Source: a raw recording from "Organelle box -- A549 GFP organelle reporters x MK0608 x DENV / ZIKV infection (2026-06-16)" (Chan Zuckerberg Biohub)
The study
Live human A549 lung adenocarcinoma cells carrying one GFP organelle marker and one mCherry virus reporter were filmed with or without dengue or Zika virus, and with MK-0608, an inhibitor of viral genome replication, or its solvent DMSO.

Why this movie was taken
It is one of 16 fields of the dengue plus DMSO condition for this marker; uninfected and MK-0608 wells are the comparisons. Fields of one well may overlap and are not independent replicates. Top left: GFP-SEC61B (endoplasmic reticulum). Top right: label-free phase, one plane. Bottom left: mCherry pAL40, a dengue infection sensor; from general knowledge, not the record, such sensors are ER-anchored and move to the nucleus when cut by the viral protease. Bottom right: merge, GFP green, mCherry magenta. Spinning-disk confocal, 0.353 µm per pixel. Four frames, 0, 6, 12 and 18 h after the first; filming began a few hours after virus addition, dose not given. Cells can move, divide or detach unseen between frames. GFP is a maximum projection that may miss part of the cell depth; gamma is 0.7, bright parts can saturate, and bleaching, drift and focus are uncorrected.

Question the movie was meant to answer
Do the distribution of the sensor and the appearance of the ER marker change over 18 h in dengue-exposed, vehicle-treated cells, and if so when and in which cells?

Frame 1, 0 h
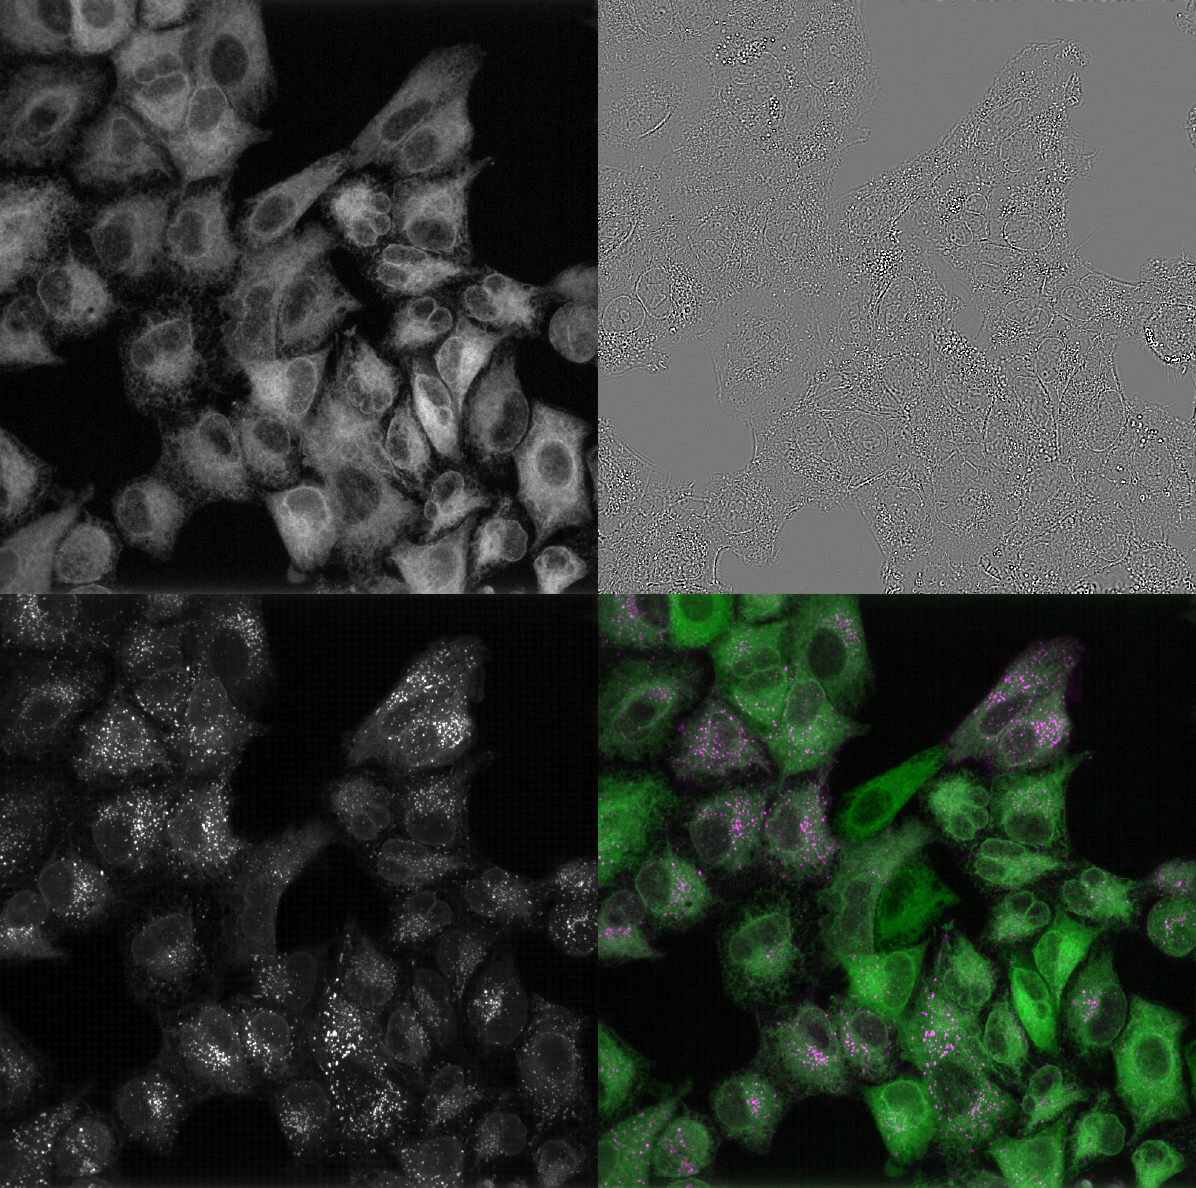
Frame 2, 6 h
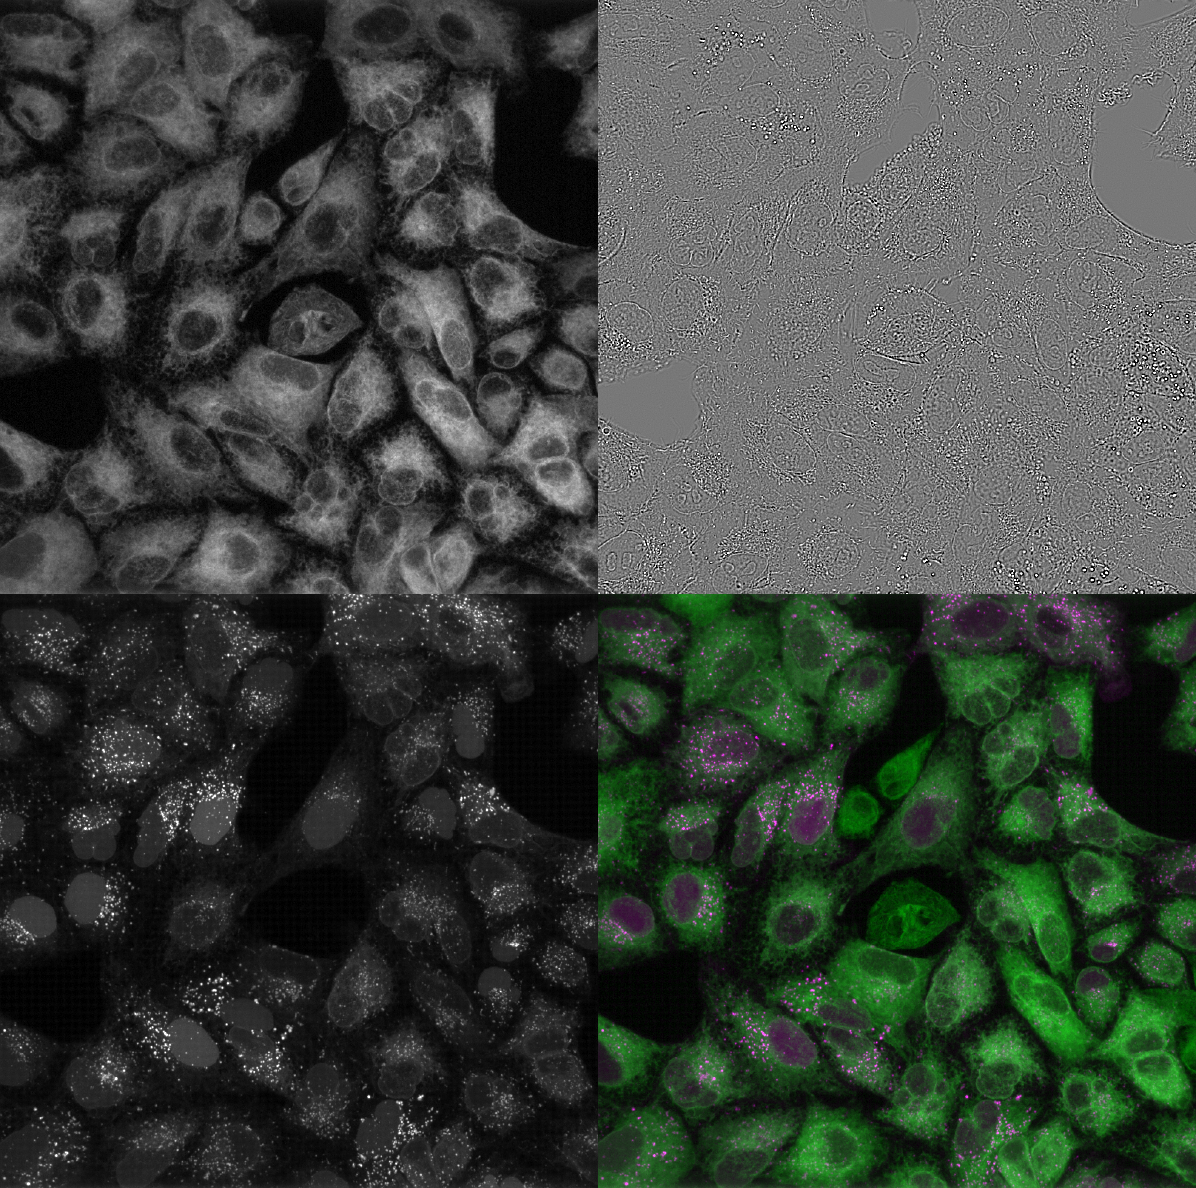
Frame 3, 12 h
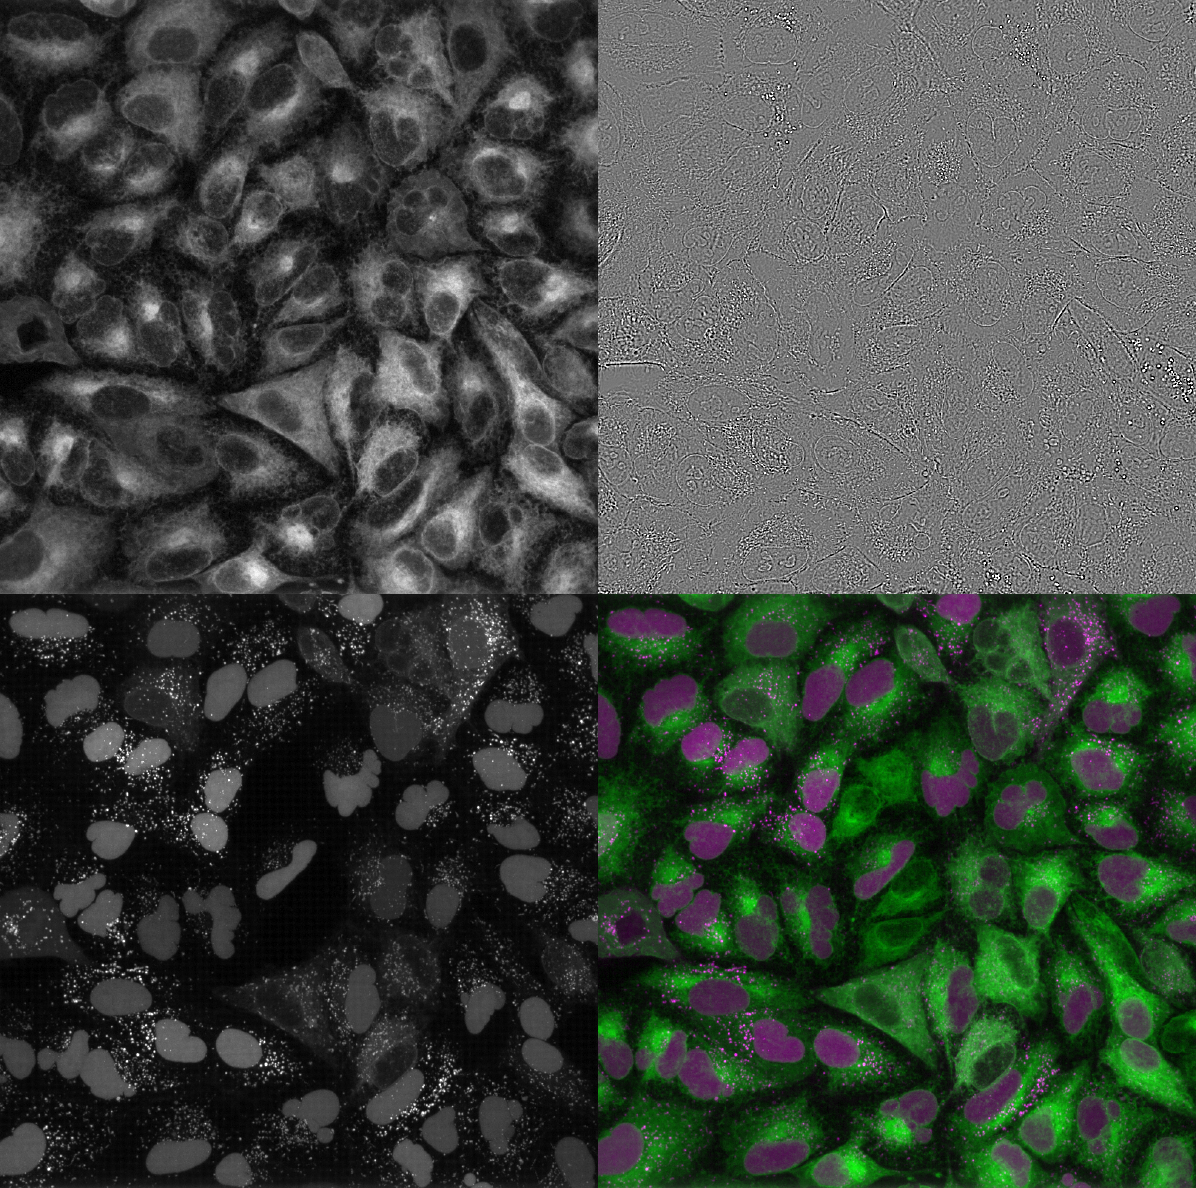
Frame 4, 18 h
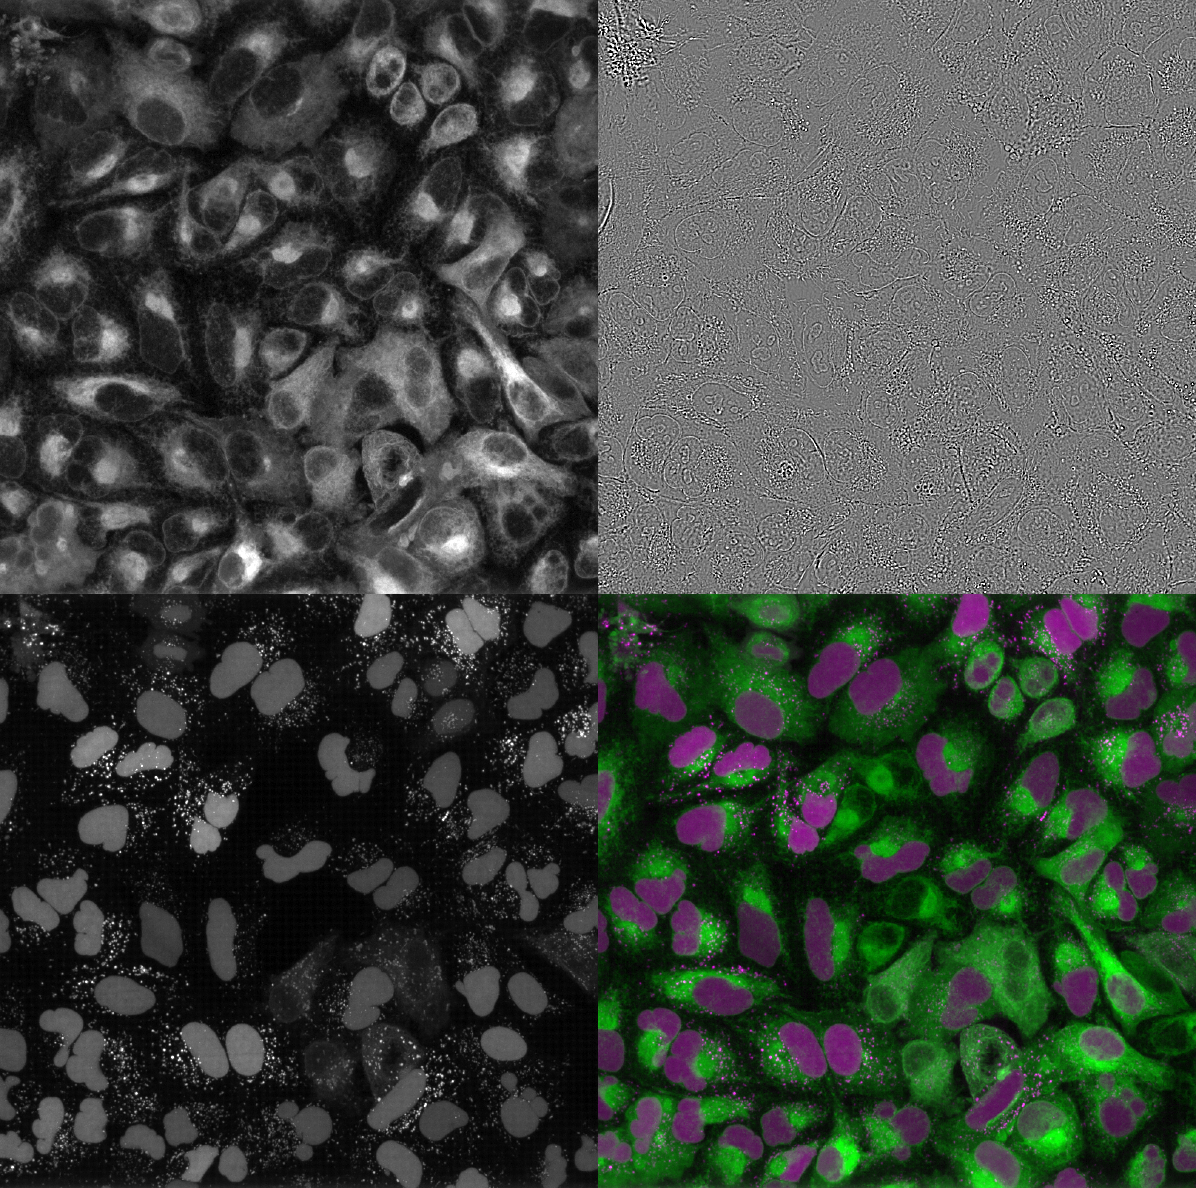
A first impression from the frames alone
Sensor-silent sister pairs both acquire dense ER, suggesting unreported infection passed through division. Seen: these cells have almost no mCherry. The central pair has mostly ordinary ER at 12 h and dense ER on one side of the nucleus at 18 h, and the smaller pair also has dense ER by 18 h. Inference: both members of a pair changing in the same interval suggests that the mother was infected before or around mitosis and both daughters inherited viral RNA or replication membrane. It would also show that ER packing does not depend on the sensor being cut or overexpressed, making these cells an accidental control for sensor artefacts. Recent division and small cell size could also make ER look dense.

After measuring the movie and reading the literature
Reporter-free cells also show dengue-type ER clumping
In one dengue-exposed well, 8 of 12 cells with no visible infection reporter developed a bright clump of endoplasmic reticulum like that of reporter-carrying neighbours, against 0 of 5 reporter-free cells in uninfected or drug-treated wells, but nothing shows that infection was passed on when cells divided.

Dengue rearranges the endoplasmic reticulum of its host cell. In this well most cells report infection by moving a cut mCherry sensor into the nucleus, and by 12-18 h their ER gathers beside the nucleus. A few cells carry no detectable sensor, and so ask whether the ER change needs it.

First, what is missing or negative. No viral antigen was stained, so infection of sensor-free cells is inferred. The claim that infection passed through division gains no support: at a ratio cutoff of 2.5, sisters agree in 2 of 3 usable pairs, while unrelated cells at the rate of sensor-cut neighbours (57 of 74) would agree in about 0.65. That test is weak, but no excess is seen.

Seen. Two sensor-free families exist in C1_8: one cell replaced by two between 0 and 6 h, another mitotic-looking at 6 h and replaced by two by 12 h. Their mCherry stays at background (0.002-0.004). At 18 h three of four daughters pass 2.5 (2.53, 2.73, 4.32); the fourth stays at 2.14, within the control range. The upper sisters changed at different times.

Census. Across three fields of this one dengue well, 8 of 12 sensor-free cells pass at 18 h; four do not (2.43, 2.14, 1.69, 1.33). In controls 0 of 5 pass: two sisters in uninfected A1_5, and two sisters plus one cell in the MK-0608 field D1_12, highest 2.24. The control sisters were first seen as two at 6 h, so recent division is a poor explanation; an apparently undivided sensor-free cell in C1_9 reached 4.66. Fields of one well are not replicates. ROIs were drawn by hand. The drug well has cut-sensor nuclei too, 4 of 22 passing the disk cutoff, so it is a reduced-change control.

Limits of the data. Maximum projection could make thick, rounded cells look dense, and height was not measured; the same projection in controls did not do so. Saturation occurs in C1_9 but would lower the ratio. Sampling every 6 h hides onset and lineage.

Inference. The best reading is ordinary infected cells without visible sensor. Detectable sensor, or its cleavage, is not required for dense ER in these eight cells. Bystander stress remains possible.

Literature. The record names no paper or result. Dense perinuclear ER in flavivirus infection, with NS proteins and dsRNA, is in PMC10754076; ER rise with a cut nuclear reporter is in PMC9640912. I found nothing on sister cells, and this movie cannot settle that. It is a useful control, not a new process.

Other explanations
1. Normal ER after division or small cell size: about 5%. Against: sensor-free sisters in A1_5 and D1_12 stay at 1.7-2.0 by mask 12 h after first seen as two (2.24 maximum by hand ROI at 18 h); the apparently undivided C1_9 cell changes. Limit: only two control pairs, and A1_5 sisters are larger.
2. Bystander or stress response in uninfected sensor-free cells of an infected well: about 15%. For: no antigen test; not all sensor-free cells change. Against: same shape, place and time as in sensor-cut neighbours.
3. Mother infected and daughters inherited infection: possible for a pair, not distinguishable from 4. Uncut or absent sensor cannot date infection; sister agreement is at the neighbour rate (2 of 3 against 0.65).
4. Daughters infected separately, or no role for division: sufficient for all the data, and simpler.
5. Bleed-through, display, focus, projection or saturation: under 5%. The GFP maximum projection can make a thick, rounded region look dense and can miss depth, and the 6 h sampling and downsizing hide the transition. Same projection, contrast and layout in control wells gave 0 of 5, but cell height was not measured.

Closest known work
Nearest opened: PMC10754076 (passages). Flaviviruses gather host ER into dense perinuclear main replication compartments; Zika is shown live with an ER-marker line, with NS proteins and dsRNA at the clusters, and the text says dengue does the same (Figure S2B-E, not viewed). Same: dense perinuclear ER, in cells with an ER marker described without a protease sensor. Differs: SEC61B in A549, sensor-free and sensor-cut cells side by side, no sister tracking there in the passages read.
PMC9640912 (passages): ER-anchored, protease-cut nuclear reporter plus ER marker; perinuclear ER signal rises with the nuclear reporter in dengue-infected U2OS cells, not in mock. Differs: all analysed cells carry the reporter; no passage on daughters found.
PMC13337110 (abstract only): mitotic ER redistribution in uninfected cells.
Searches on infection passing to daughter cells gave no direct match in titles and abstracts. What is left as new: only that sensor-free cells in the same field change too, a control result.

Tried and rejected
Automatic sensor-negative masks work at 0-6 h and in controls, but at 12-18 h in C1 also catch cytoplasm emptied of cut sensor, so C1 cells were hand-drawn and checked for dark nuclei. Random-disk and whole-field contrast mix in gaps and edges (uninfected disks above 2.5 at 18 h: 0.26-0.28), so they are field-level context only. Disk value for A1_5 sister b at 18 h is 2.47, close to lower d 2.48, and includes neighbours; its mask gives 1.96, hand ROI 2.24. The A1_5 mother at 0 h was 2.22. C1_14 lineage at 18 h is uncertain and left out of sister agreement; including it as a pair at 2.5 would make 2 of 4. C1_9 cell c (4.69) has uncertain earlier history. C1_8 right-edge cell (3.52) is cut by the frame and its ROI includes gaps. Side observation corrected: in D1_12 22 cut-sensor nuclei were found at 18 h, of which 4 exceed 2.5 (median 1.87); the drug well is thus not infection-free and not wholly without ER change.

